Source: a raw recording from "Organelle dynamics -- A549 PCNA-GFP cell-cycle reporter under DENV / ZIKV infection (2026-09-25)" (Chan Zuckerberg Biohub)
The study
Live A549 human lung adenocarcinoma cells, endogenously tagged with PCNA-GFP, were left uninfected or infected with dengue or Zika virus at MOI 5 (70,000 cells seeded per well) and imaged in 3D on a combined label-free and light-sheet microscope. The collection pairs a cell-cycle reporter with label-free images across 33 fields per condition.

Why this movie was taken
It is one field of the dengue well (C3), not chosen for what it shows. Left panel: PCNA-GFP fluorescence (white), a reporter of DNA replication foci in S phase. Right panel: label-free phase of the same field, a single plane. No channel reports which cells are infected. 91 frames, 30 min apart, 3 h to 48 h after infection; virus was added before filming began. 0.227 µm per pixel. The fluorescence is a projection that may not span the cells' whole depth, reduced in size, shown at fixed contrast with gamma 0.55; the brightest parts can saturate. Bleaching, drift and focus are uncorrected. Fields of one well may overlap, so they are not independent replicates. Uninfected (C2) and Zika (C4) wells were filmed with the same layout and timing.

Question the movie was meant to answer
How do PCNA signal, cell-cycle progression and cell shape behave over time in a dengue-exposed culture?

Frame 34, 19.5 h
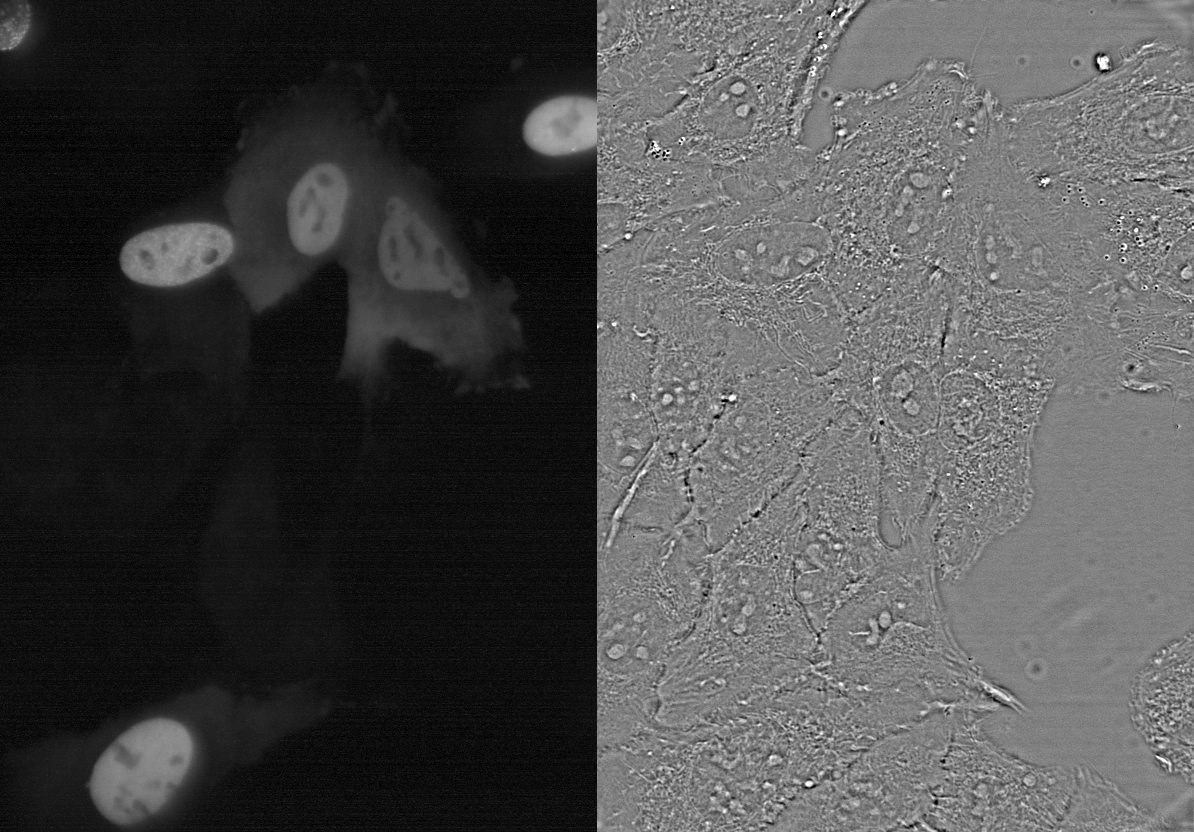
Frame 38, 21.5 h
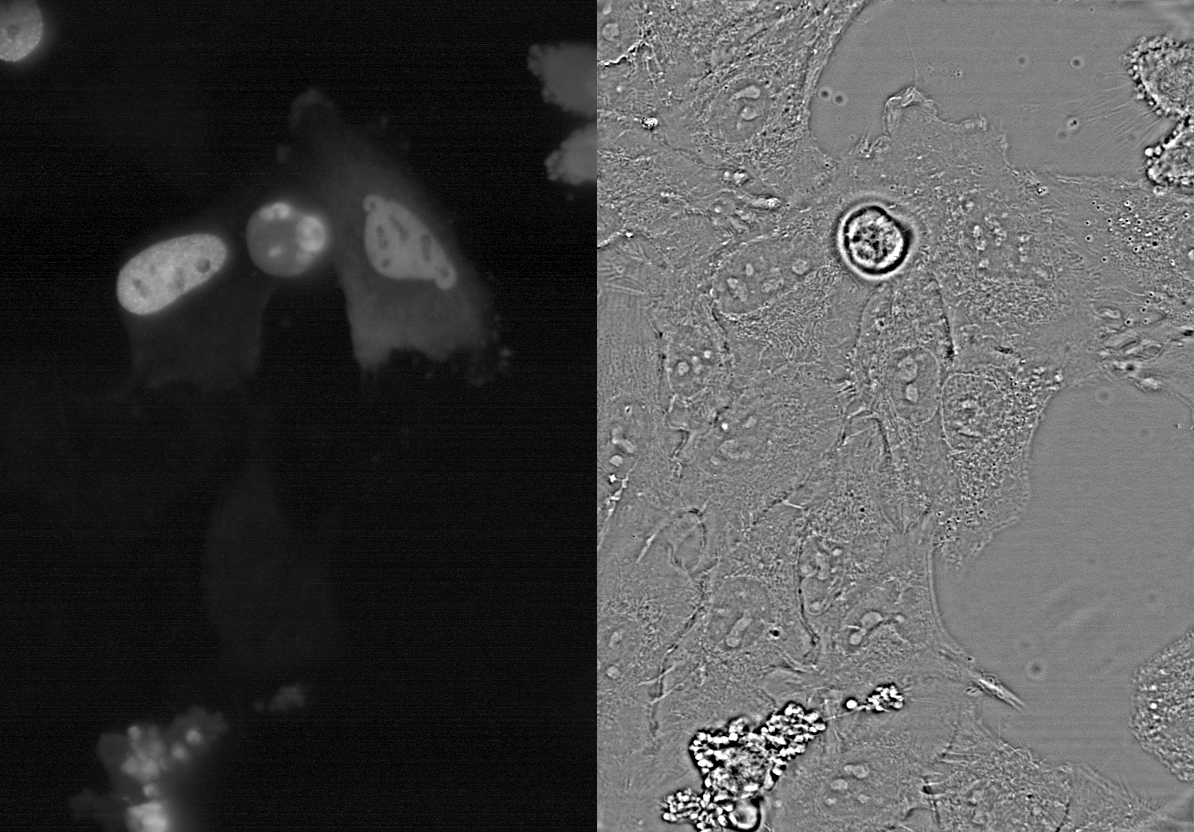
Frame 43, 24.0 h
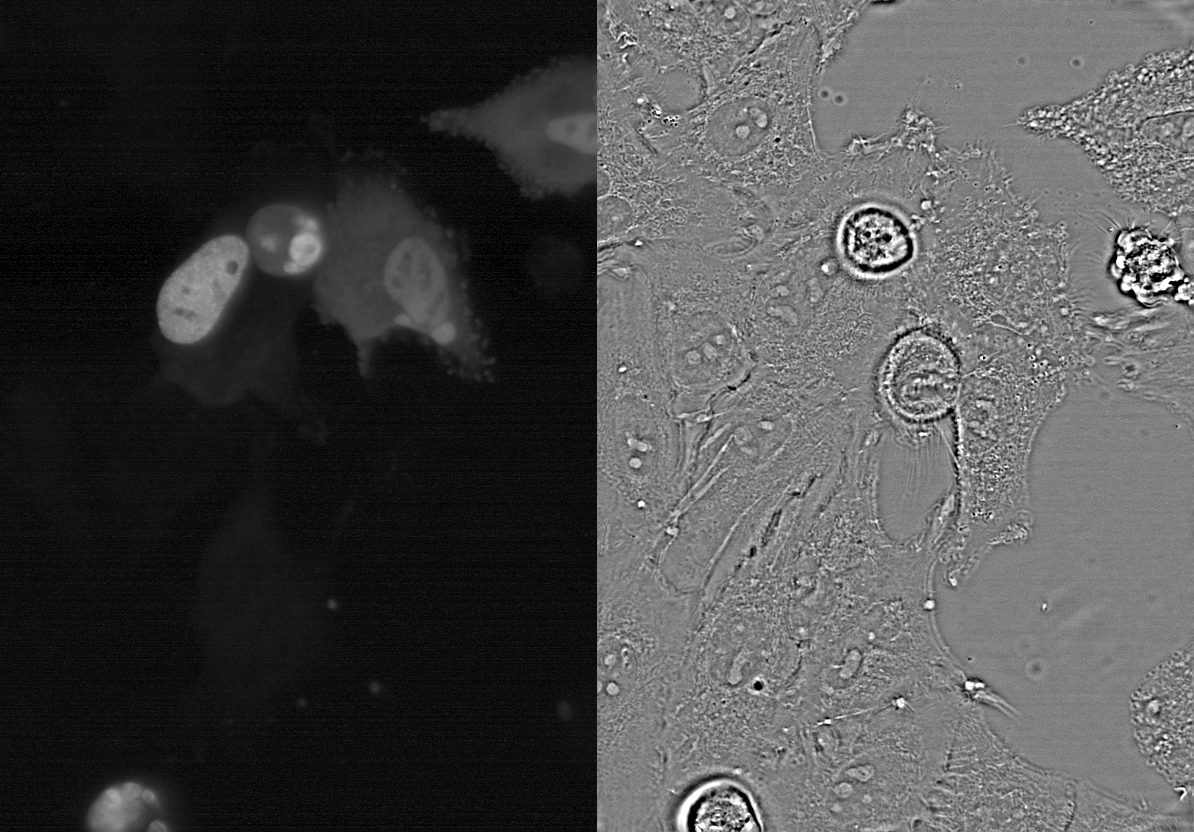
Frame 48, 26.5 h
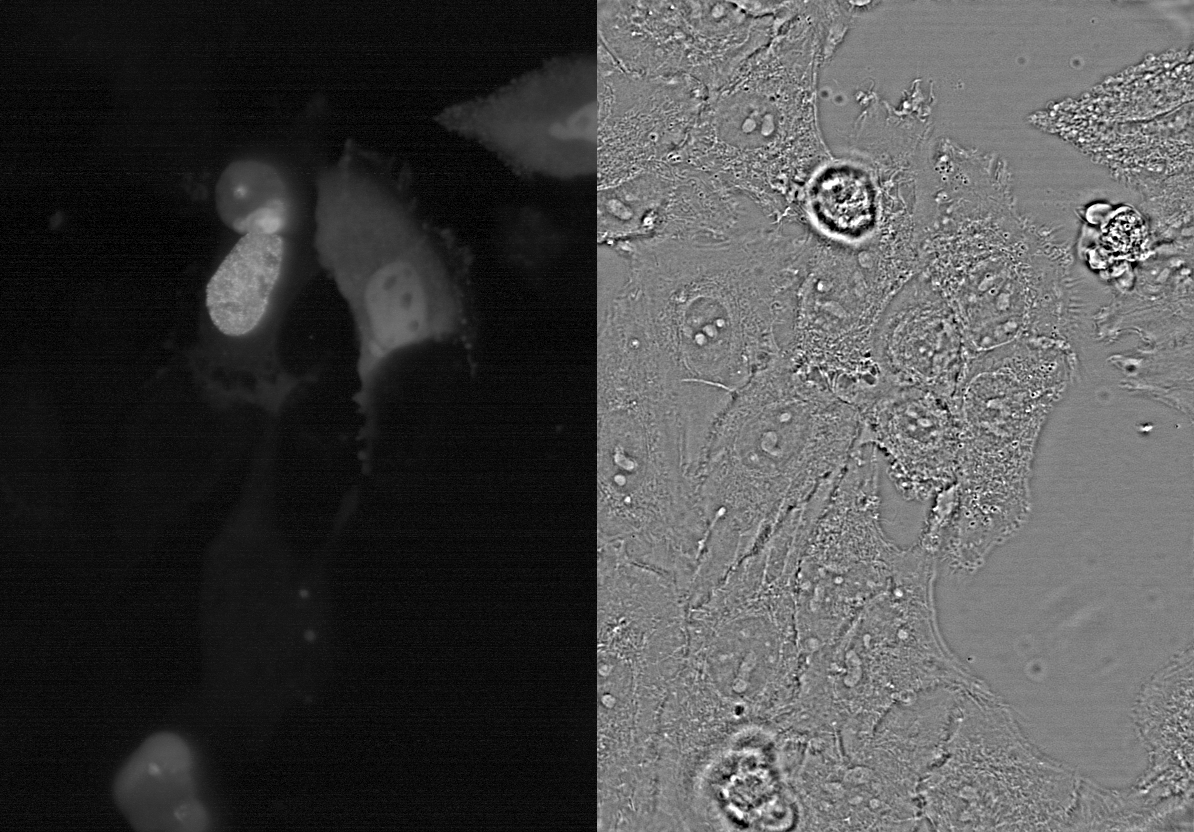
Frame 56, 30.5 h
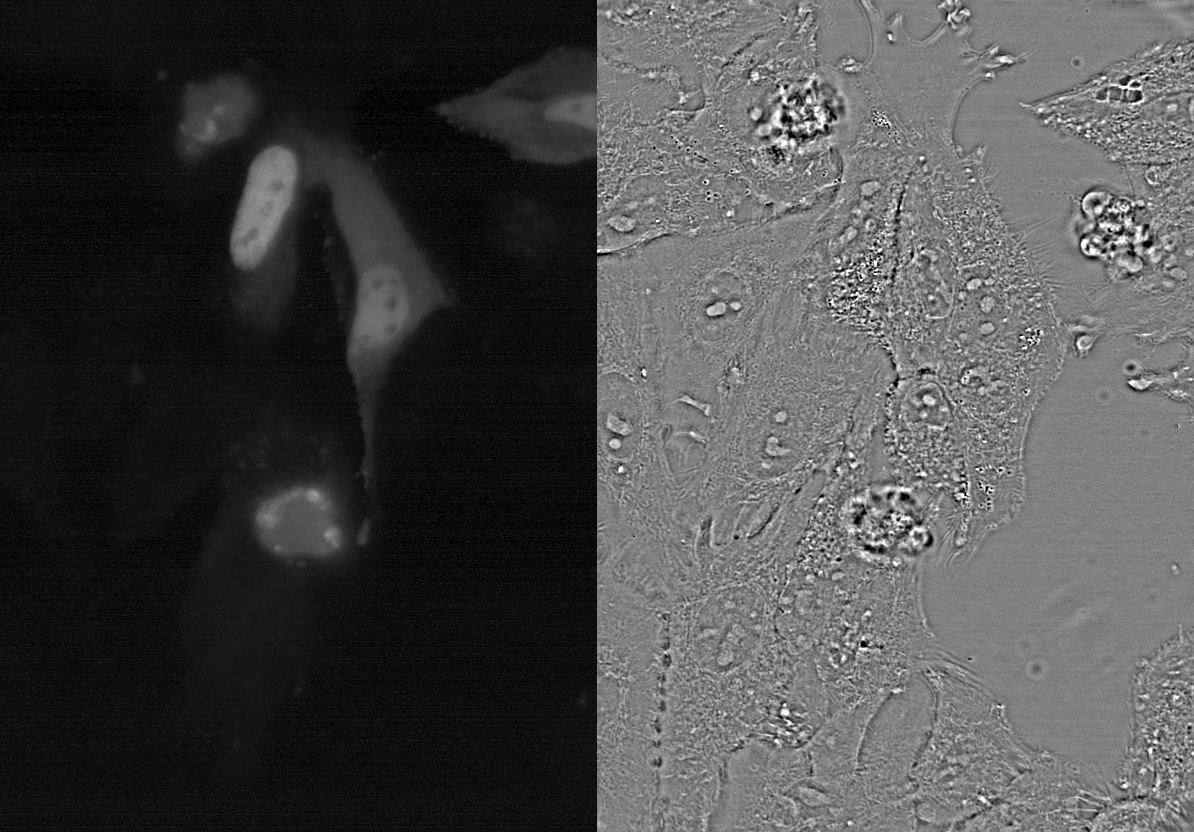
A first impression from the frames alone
Nuclear PCNA enrichment is lost and then regained, while the end lobes stay bright. Seen: at 23.5-24.5 h the main nucleus fades almost to the cytoplasmic level while rounded lobes at its end stay PCNA-rich. By 26.5-28.5 h the main nucleus is again clearly enriched with sharp nucleoli, and only a small bright body remains. Known: nuclear envelope ruptures leak soluble nuclear protein, can be resealed, and often occur at blebs. Inferred: the main compartment may have ruptured and been repaired while the lobes were sealed off. The cell then stays focus-free to 48 h, so resulting DNA damage could help hold it in G1, but this is speculative.

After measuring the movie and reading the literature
A misshapen nucleus leaks, refills, then leaks again
In one dengue-exposed lung cancer cell, PCNA abruptly left the nucleus for the cytoplasm twice between divisions, returning fully the first time and only slightly the second, as if the nuclear envelope had torn; a cell in another field did it once.

Against the claim first: nuclear enrichment is not shown to return after the episode the reader named, and the test that would decide, the ratio in 3D, cannot be run on these projections.

PCNA is normally concentrated in the nucleus, so a torn envelope should spill its soluble part into the cytoplasm until repair. At 23.5 h the main nucleus fell from 4713 to 3553, its ratio to the perinuclear ring from 3.7 to 2.5, and lobe/main rose to 1.40 half an hour later. Whole-cell signal stayed flat while nuclear excess fell by a third. The loss is real. Later brightening is shared by the cytoplasm of a contracting cell: the ratio bottoms at 2.26 and settles near 2.7. A one-sided cytoplasm measure saw no ratio fall, but it runs into the cell edge.

The better case is an earlier episode in the same nucleus. Between 17.5 and 18.5 h it fell from 4261 to 1991, ratio 5.1 to 2.3, then refilled to 5003 and 4.05 by 21.5 h. Summed signal of both sister cells held at 64.2, 65.8 and 64.5 while far-side cytoplasm rose about 25% and the sister nucleus did not fall. Against it, the near ring barely rose and the lobe dimmed too, one whole-cell mask varied from 27 to 45, and a left nucleus dipped 8%. Projection depth therefore keeps about 0.2.

In another dengue field one multilobed daughter fell from 4764 to 3225 in one frame, ratio 4.70 to 2.81, and recovered in about 1.5 h, its sister steady. That makes three drops in 2 of about 12 well-seen daughters in three dengue fields, against 0 of about 15 tracks in two uninfected fields. The difference is not significant, the screen is weak for lobed nuclei, there is one well per condition and infection is unmarked. Dengue cannot be credited.

Repeated rupture of blebbed nuclei soon after mitosis is known; the nearest paper opened reports 2.2 ruptures per wild-type bleb (PMC13761373). Slow recovery in repeatedly rupturing nuclei is also known (PMC4962089). What remains new is endogenous PCNA in dengue-exposed A549 cells and one episode with a lobe outshining the leaking body. Damage-driven arrest was not tested, and DNA damage in blebs can be independent of rupture (PMC12669966).

Seen: nuclear loss in three drops, recovery in two. Inferred: rupture, 0.7-0.8 each. Untested: hole, repair machinery, cause.

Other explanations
1) Projection depth, focus or tilt, about 0.2 (could the processing have produced it? partly). For: the projection may not span the cell, the nucleus moved fast at f30-33, the ring barely rose, a left nucleus dipped 8%, one whole-cell mask varied widely. Against: union signal flat and far-side cytoplasm up about 25%, sister nucleus not falling, area not shrinking at f41-43. Gamma and size reduction could change amounts but not make one nucleus drop beside a steady one.
2) Cytoplasm thickening: likely explains the later low ratio and the apparent absolute 'regain' at f44-60, where nucleus and ring rise together. It cannot lower absolute nuclear signal at f32 or f42; about 0.05 for the drops.
3) Altered nuclear import or export without a hole, about 0.08: hard to fit with loss in one frame and return in hours; could add to the lasting low ratio.
4) Cell-cycle change in PCNA, below 0.03: S-phase exit gave even nuclear signal without cytoplasmic gain in an uninfected cell (f14-15).
5) Mitosis or death: rejected; nucleus stays visible with nucleoli and the main cell survives to 48 h.
6) Bleaching, saturation, repeated frames: rejected; signal recovers, levels are below saturation, no duplicate fluorescence frames.

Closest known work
NEAREST, PMC13761373 (opened): NLS-GFP time-lapse in MEF and HT1080; blebs form mostly within 12 h after mitosis, usually before rupture, 2.2 ruptures per wild-type bleb. Same: early post-mitotic nucleus, lobes, repeated loss. Left as new: endogenous PCNA in A549, dengue-exposed culture, a lobe brighter than the leaking body; no claim about the last was found in passages read, which is not a full search.
PMC4962089 (opened): repeated ruptures at protrusions in lamin A/C-deficient cells, mean recovery half-time 54 min, longer in repeatedly rupturing nuclei; warns that focus change mimics rupture and uses an H2B reference, absent here.
PMC12669966 (opened): DNA damage rises in blebbed nuclei independently of rupture, against the reader's damage-to-arrest chain.
PMC7354628 (opened): dengue and Zika NS2B3 cleave nucleoporins in Huh-7, fixed-cell and blot evidence; no live rupture in passages read.
PMC3342953 (Vargas 2012): attempted, not in the open collection. PMC3206950 and PMC5464964: abstracts only.

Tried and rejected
First screen missed the known event, so its negatives were dropped; the second recovered the 23.5 h drop only, its other hits matching mitosis, death, S-phase exit or track changes on the sheets viewed. First segmentation crashed. Far-cytoplasm medians and the one-sided cytoplasm after f41 were too dependent on cell outline. A third leak after 38 h in the narrowed cell cannot be separated from thickness and is not claimed. G1 arrest: not tested.

